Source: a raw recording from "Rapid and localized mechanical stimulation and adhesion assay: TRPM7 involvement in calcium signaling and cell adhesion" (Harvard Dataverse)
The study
The authors vibrate the gel beside human umbilical vein endothelial cells (HUVECs) with a glass probe and record intracellular calcium. One series varies the gel coating to vary adhesion; another compares TRPM7 siRNA with non-targeting siRNA.

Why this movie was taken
It is one of many single-field recordings in the coating series, collected to compare conditions; it was not chosen for what it shows. The 20 kPa polyacrylamide gel had no crosslinker and no fibronectin; no siRNA; 37 °C. Left: DIC. Right: same field, YPet/ECFP ratio of the Cameleon calcium sensor (higher = more calcium), log colour scale: blue ≤1.5, cyan 2.0, green 2.7, yellow 3.7, red ≥5. Brightness follows sensor fluorescence; colour in dim areas is unreliable. 40x widefield, about 0.4 µm per pixel (inferred). 30 unevenly spaced frames, 0–554 s: every 30 s to 120 s (frames 1–5), a gap to 226 s (frame 6), about every 5 s to 305 s, then 314 s and every 30 s. The stimulus (about 207 Hz, probe about 6 µm from the cell edge) fell in the gap and was not filmed; probe position is not logged. Channels smoothed and background-subtracted; no bleach or drift correction.

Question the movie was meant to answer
Does the calcium ratio or the cell's appearance differ before and after the vibration on an uncoated gel, and if so when and where?

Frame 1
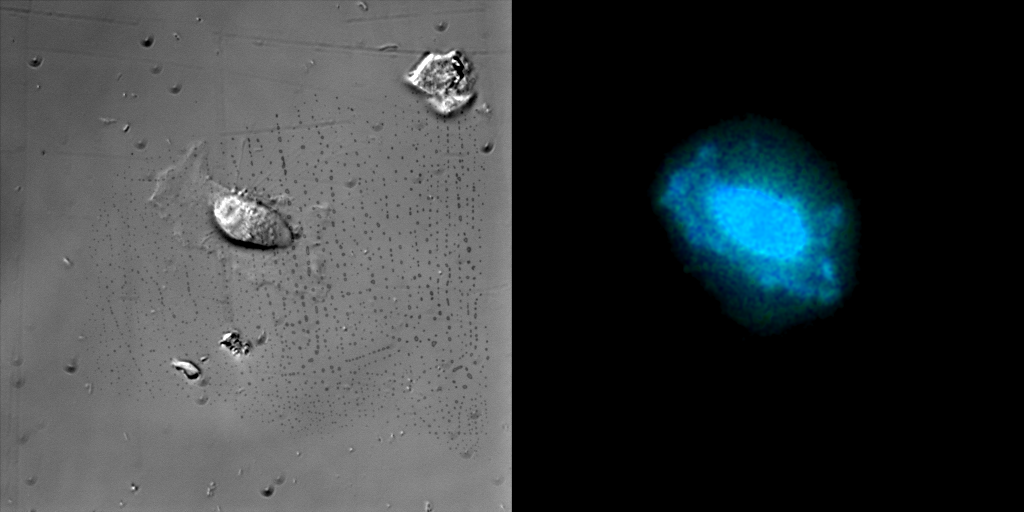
The system is a single human umbilical vein endothelial cell carrying Cameleon, whose YPet/ECFP ratio rises as calcium binds its calmodulin domain. Endothelial cells normally keep cytosolic calcium near 100 nM by pumping it out across the plasma membrane and into the endoplasmic reticulum. Force can raise it by opening mechanosensitive channels, with TRPM7 the candidate in this study, or by triggering store release. Integrins bound to matrix and coupled to actin are a likely route for gel motion to reach those channels. This gel has neither fibronectin nor crosslinker, so the experiment asks whether vibration still evokes a signal when specific adhesion should be weak.

Before stimulation the cell is at rest: its ratio is below about 2 throughout the well-lit cell body, with no hot spot or wave. The body is compact and raised in DIC, yet faint, thin sheets extend from it, and patches of sensor at opposite ends coincide with them. The cell has therefore spread partly, probably on serum proteins or its own secreted matrix. The brighter centre mainly reflects cell thickness, and some of the surrounding dim signal may be out-of-focus light. The other rounded body nearby shows no sensor signal; it may be a non-expressing or dying cell.

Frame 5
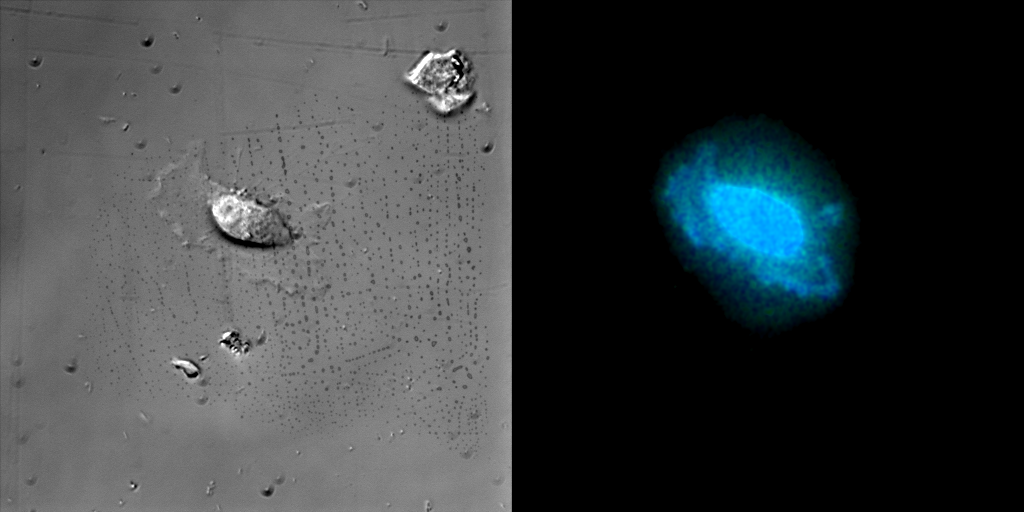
The cell holds its calcium at rest while its thin margins keep remodelling. This is the fifth frame, so by the recording schedule it falls at about 120 s rather than 76 s, still before the vibration. The Cameleon ratio stays below about 2 throughout the well-lit body, with no sustained rise or travelling wave, so extrusion and uptake are probably balancing leak. Briefly, early in the interval, one flank of the body read slightly higher and the opposite flank lower; this paired rim is better explained by slight misalignment of the two sensor images than by local calcium entry.

The thin sheets change shape around a nearly stationary body: their margins become more ragged and distinct in DIC, and the peripheral sensor patches rearrange alongside. Actin-driven ruffling and retraction probably cause this, though a small focus change could sharpen the edges too. The cell is therefore alive and motile on uncoated gel, and such edge movement after the stimulus would not by itself indicate a response.

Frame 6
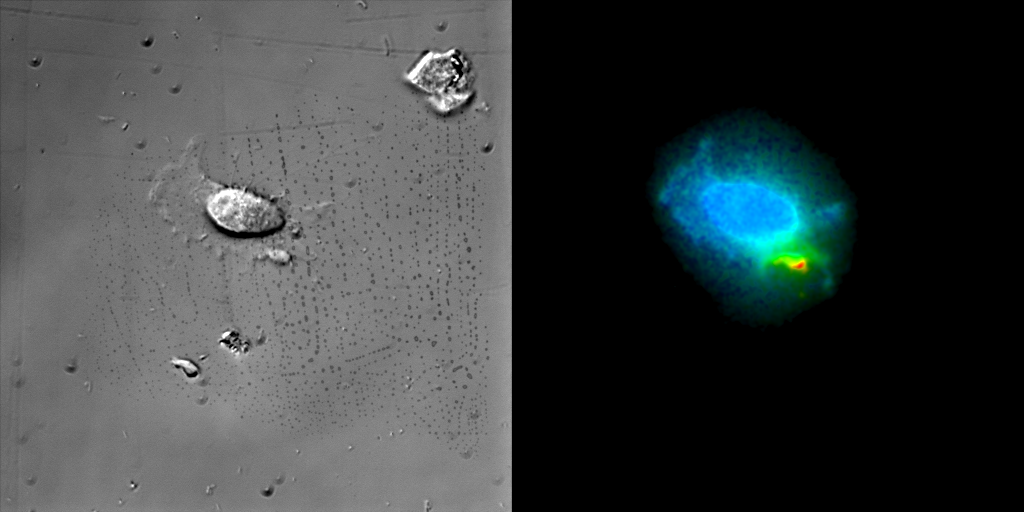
The cell now carries a sharply confined high-ratio site where it has lost spread area, while most of its body stays at rest. By the schedule this sixth frame is at 226 s, the first after the vibration. On one side the thin sheet has largely gone, leaving a faint distal patch; the body has rounded its pointed end and shifted about 3 µm away, and a small raised lump has appeared in DIC where the Cameleon ratio reaches nearly 5. The sheet has probably retracted or torn and collapsed into that lump.

Calcium entry through damaged membrane or stretch-opened channels could explain the signal. In HUVECs on fibronectin gels, chelating external calcium abolished most vibration responses (PMC3203865), which favours entry over sensor damage or debris. The body reads about 1.8 on its far side and 1.9 beside the lump. Calcium may only just be starting to spread, since filming resumed soon after the stimulus, or the lump may be poorly connected; out-of-focus light could also raise the near rim.

The timing and one-sidedness fit a probe effect, but neither the event nor the probe position was recorded. A very brief whole-cell transient could have been missed.

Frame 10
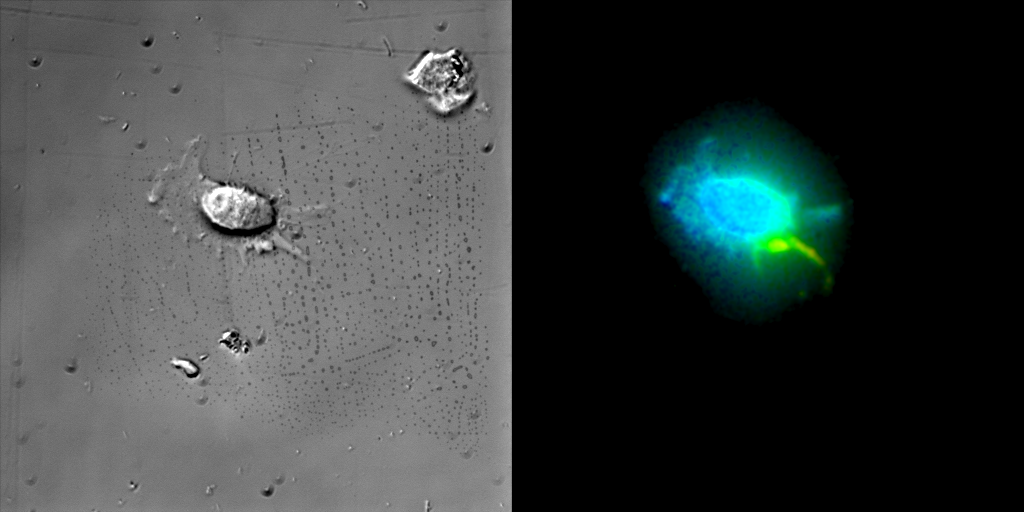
The endothelial cell is drawing the collapsed edge back in while calcium passes its local peak and spreads weakly into the body, over about 226 to 245 s by the schedule. The excess first grows: within about 4 s the area above a ratio of 2.7 more than doubles and the lump touches 5, so entry or spread was still under way. The lump then falls to about 3.5 as it slides several micrometres toward the body and flattens. The body rises from about 1.85 to just under 2, peaking near 2.2 on the lump-facing side at about 240 s, while the far sheet only reaches 1.9. Diffusion through buffered cytosol, with extrusion opposing it, could produce this slow gradient; out-of-focus light may exaggerate the near rim.

The lump therefore looks connected to the body, and inert debris becomes unlikely. A high-ratio strand appears within seconds, and the distal patch beyond it climbs from about 2 to 3, so calcium also travels outward. That is probably too fast for actin protrusion; a retraction fibre pulled taut, or surviving cytoplasm, fits better. Calcium-driven myosin contraction may be pulling, but the frames do not show whether calcium entered through a tear or channels.

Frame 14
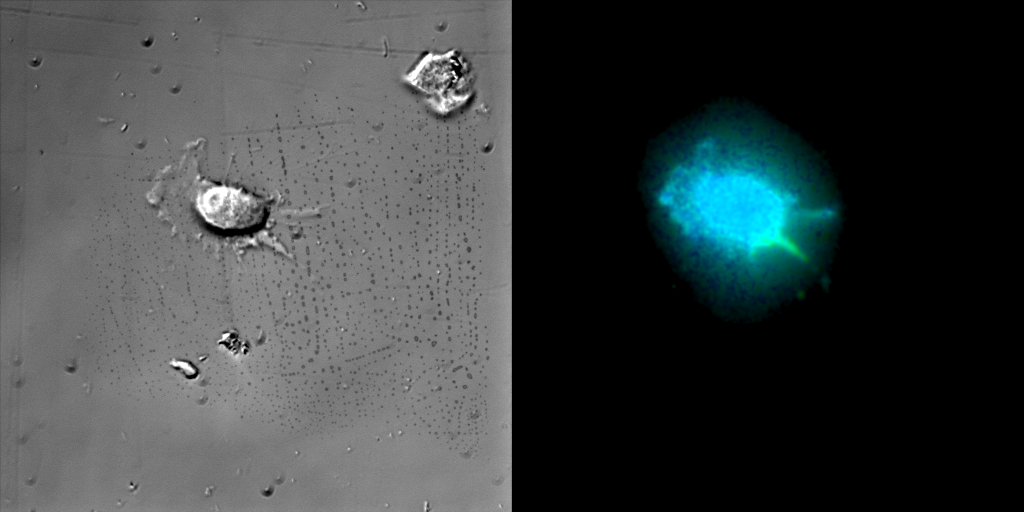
The endothelial cell is now clearing the local calcium excess as its injured-looking edge retracts, over roughly 245 to 266 s by the schedule. The highest Cameleon ratio falls from about 3.5 to 2.4, quickest at first, and nothing exceeds 2.7 after about 251 s. The lump-facing side of the body eases from about 2.1 to 1.95, while the far sheet edges up to a similar 1.94. That evening-out fits diffusion from the lump, while pumps remove the excess. In laser-wounded cells calcium peaks about 6 s after wounding, taken as hole closure, and clears over some 45 s (PMC7895973). This time course would fit resealing, but channel closure would look the same. The strand stays highest, perhaps from residual entry or slow exchange through its narrow base.

The lump merges with the body, and the strand's tip withdraws a few micrometres from the distal patch, which stays in place while its own ratio falls to about 2. The body shifts about 3 µm toward its surviving sheet, probably because actomyosin contraction pulls against that sheet's remaining adhesions. No regenerative wave appears, so the rise remains a graded, local response.

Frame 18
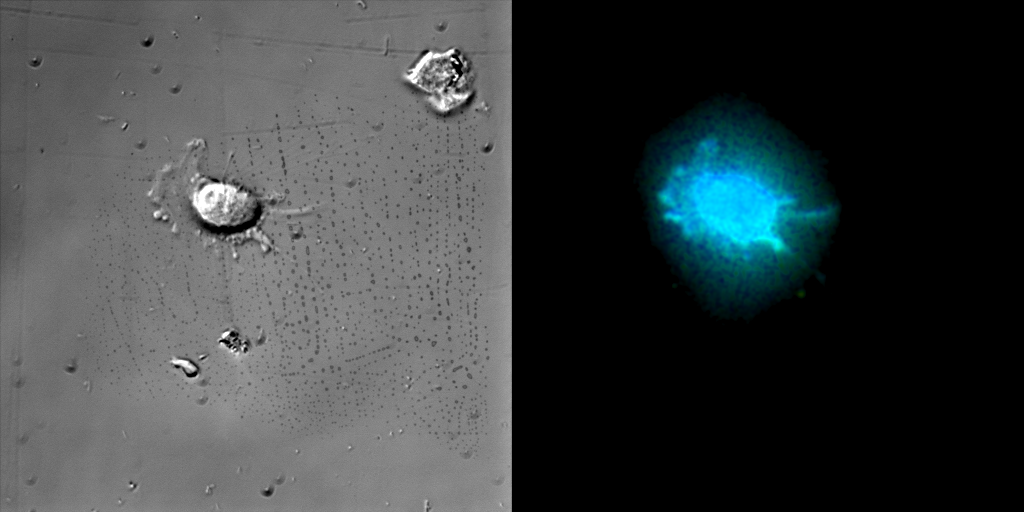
The endothelial cell is nearly back to resting calcium, while its edges keep withdrawing, over roughly 266 to 289 s by the schedule. The Cameleon ratio in the retracting strand falls gradually from about 2.4 to near 2.1, so the last excess is leaving and any remaining entry must be small. The body stays just above 1.9 with no second rise. Its opposite rims trade slightly higher and lower readings between frames, which fits sensor-image misalignment better than local entry.

The strand shortens steadily and its tip rounds into a knob, as a fibre losing its anchorage would; the faint distal patch beyond it also starts to slide inward, by about 2 µm. The body keeps creeping toward the surviving sheet, stretching a second thin process whose far tip stays anchored but dims. That sheet is also breaking up: rounded beads appear along its margin and beneath the body, probably small blebs or retraction-fibre remnants. Retraction therefore outlasts most of the visible calcium excess, perhaps through persistent myosin contraction or weak adhesion, although earlier edge remodelling may contribute.

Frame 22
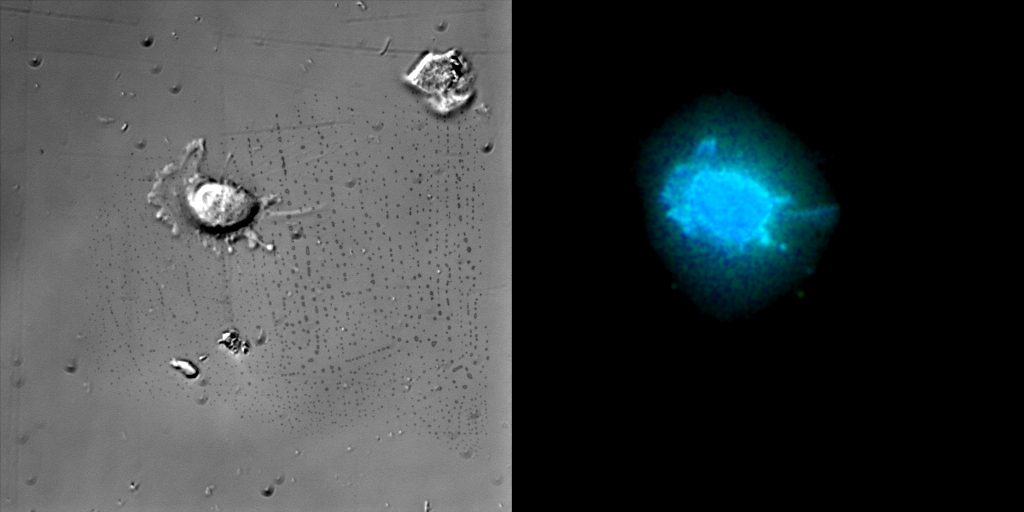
The endothelial cell has returned to its resting calcium level while its failed edge is reeled in and breaks into beads, over about 289 to 314 s by the schedule. The Cameleon ratio in the body settles from about 1.9 to the 1.86 seen before vibration, and falls a little in the retracting strand. The small ups and downs between frames are no larger than flicker, so there is no second rise or oscillation. Extrusion and uptake now match entry, and whatever let calcium in has probably resealed or closed.

The strand's thin tip draws back and ends as a round bead. Beyond it, the faint distal patch slides 5 to 6 µm toward the cell, so its hold on the gel has failed while something still tethers it. Loss of internal actin support could let membrane tension bead a thin tube this way. The second process keeps its far anchor; its shaft dims slightly, probably by thinning, while its far patch stops dimming.

The body creeps only slightly farther. The surviving sheet looks thicker and more ragged at its margin, which fits ruffling or retraction but also a small focus change.

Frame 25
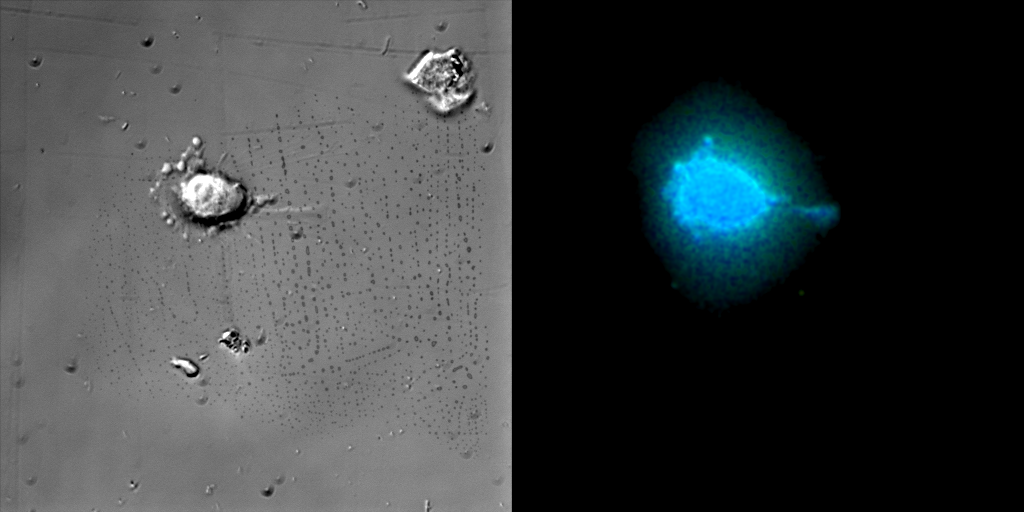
The endothelial cell is rounding up while its calcium stays near rest, over about 314 to 404 s by the schedule. The Cameleon ratio stays just below 2 across the body, with no second rise accompanying the shape change. Continued retraction therefore does not need a visible global calcium rise.

The surviving sheet first swells at its tip, then forms large round blebs as it collapses toward the body, leaving smaller beads on thin fibres. Myosin pulling on weak anchors, with membrane lifting off its cortex, could produce this. Their sensor ratio stays low, so they show no sign of a new leak. The body follows by about 5 µm in the same direction.

The beaded strand end moves inward before disappearing, suggesting it was still tethered rather than fully pinched off. The other process keeps its far patch, which begins to brighten late in the interval, so some adhesion survives even on uncoated gel.

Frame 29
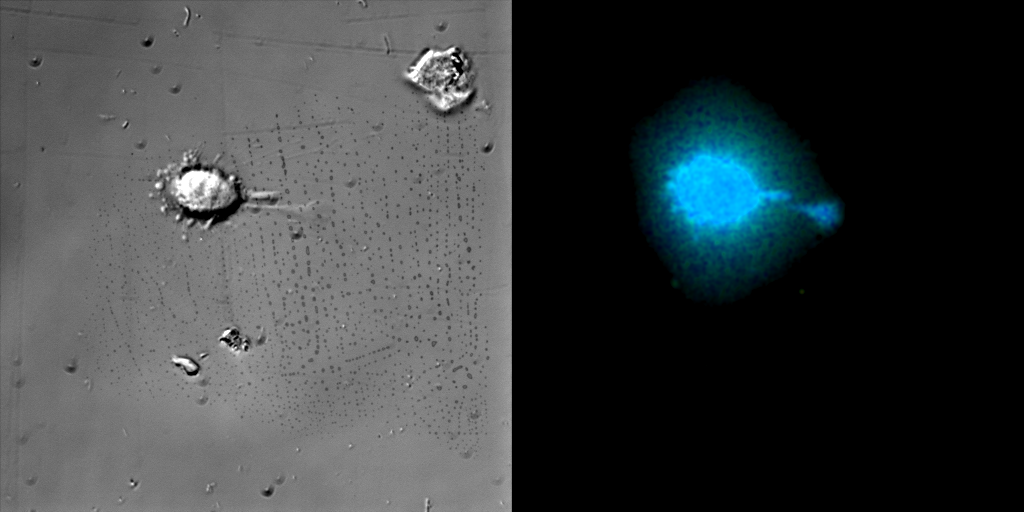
The endothelial cell is completing its rounding and partly refilling its last attached process, with calcium still at rest; by the schedule this spans about 404 to 524 s. The collapsed sheet's outer blebs draw in or shrink, mostly in the first half. Meanwhile small flaps and new blebs push out from the opposite flank at about 434 to 494 s and then shrink, leaving a fringe of small beads and short fibres around a smoother, rounder body. Blebbing therefore moves around the cell before subsiding, and renewed cortical actin and myosin beneath the blebs would probably retract them.

Beside the last process, a short sensor-filled stub smooths into a rod as the body withdraws about 3 µm. The still-anchored far patch broadens and brightens by about a third, and its end splays in DIC. Cytoplasm may be flowing into it as the body contracts, or its tip may be respreading; a focus change could add to this. Recovery of its signal argues against bleaching as the main cause of its earlier dimming.

The Cameleon ratio stays just below 2 in body and process. The early paired high and low rims fit misalignment. The shape change therefore outlasts the local calcium rise, but its cause remains unproven.

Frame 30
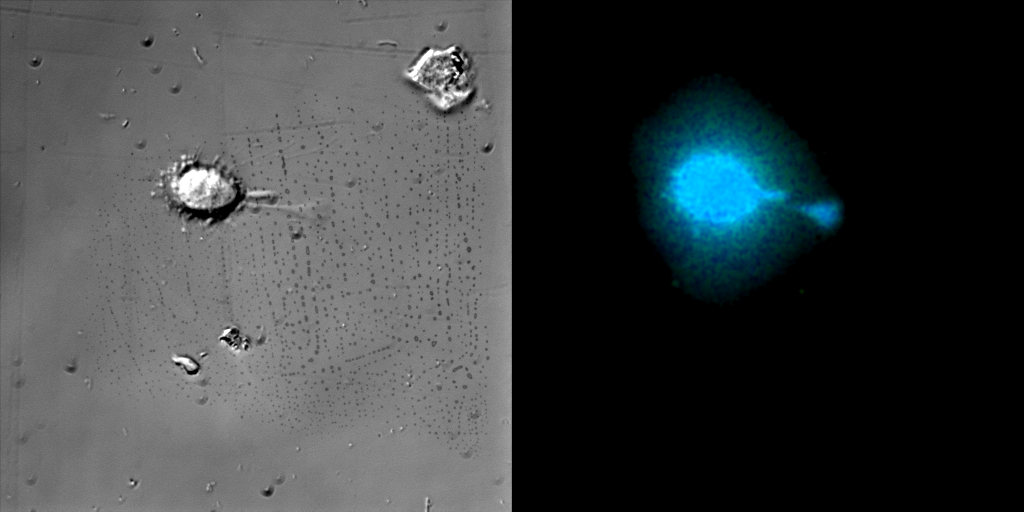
The endothelial cell ends the recording at resting calcium and still rounded, with its cortex apparently settling, in a last interval that covers only about 524 to 554 s by the schedule. The remaining beads around the body shrink or draw in, leaving a finer fringe of short spikes, probably retraction fibres and small blebs being reabsorbed as cortical actin reassembles. The body and its stub barely move, and the far patch stays anchored and slightly brighter, so the last attachment holds. The Cameleon ratio remains just below 2; a faintly higher upper rim is within the misalignment seen before.

Across the movie, the cell shows a local high-calcium site in the first frame after vibration, a weak spread into the body and recovery within about a minute, then retraction and rounding without respreading. The one-sided onset fits mechanical injury or channel opening near the probe, but this single recording cannot separate them or prove that vibration caused the rounding.

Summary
An endothelial cell keeps cytosolic calcium low by pumping out what leaks in, while actomyosin tension pulls against its adhesions. By the recording schedule (frame labels differ), this HUVEC rested at a Cameleon ratio of about 1.86 until 120 s, with thin sheets remodelling around a compact body. At 226 s, after the unfilmed vibration, one sheet had collapsed into a lump at a ratio near 5 while most of the body stayed low. The high area more than doubled by 230 s, then shrank. By 245 s the lump had moved inward and fallen to about 3.5; the body had reached almost 2, and about 2.2 on the lump-facing side. Diffusion with extrusion probably explains this. The cell was near rest by about 289 s and at rest by 314 s, having probably resealed its membrane or closed channels; which is unknown.

Retraction continued. The body moved roughly 20 µm away from the collapsed side, the opposite sheet blebbed and collapsed by 404 s, and the cell ended rounded at 554 s, held by one process.

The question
The movie answers partly. Calcium differs clearly: frames 1–5 (0–120 s) show no hot spot, whereas frame 6 (226 s) shows one at the collapsed edge. Frames 7–10 show its weak spread into the body, and it has largely cleared by frame 18 (289 s). The body-wide rise is small, about 0.1 in ratio, though a larger transient could have been missed in the gap.

Appearance also differs: one sheet is lost by frame 6, the other collapses by frame 25 (404 s), and the cell is rounded in frame 30. Edges already moved before stimulation, the probe's position is unknown, and there is no unstimulated control, so timing supports a response without proving vibration caused it. Of three other uncoated recordings, one shows a similar one-sided rise without rounding and two show no clear rise; in one fibronectin-coated cell the whole cell reaches 5. A weak, local response may therefore be typical here, but rounding is not; these are single cells.

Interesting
1. The strong local calcium excess triggered no visible regenerative wave. In HUVECs on fibronectin gels, global responses predominate, and blocking PLC, depleting stores or inhibiting myosin light chain kinase leaves mostly local ones (PMC3203865). Weak adhesion may likewise fail to recruit store release, or the cell may extrude calcium first. I am fairly sure about the filmed period only. Image through the stimulus, with a membrane-impermeant dye to detect tearing, and compare calcium-free medium with store depletion.

2. Retraction and blebbing continued after calcium returned near rest. A brief signal may have switched on lasting Rho–myosin contraction, or weak adhesions may simply have failed. The sequence is clear; the cause is a guess. Test ROCK or myosin inhibitors, calcium chelation, and sham-stimulated cells.

3. One distal attachment survived on uncoated gel while another slid in. The survivor's patch dimmed by about half, then brightened more than twofold as the body rounded. Cytoplasm pushed in by contraction, or local respreading on secreted matrix, could explain this. I am moderately sure it stayed attached but unsure why it brightened, since focus may contribute. Image paxillin, secreted fibronectin and a volume marker in three dimensions, with integrin-blocking antibodies.

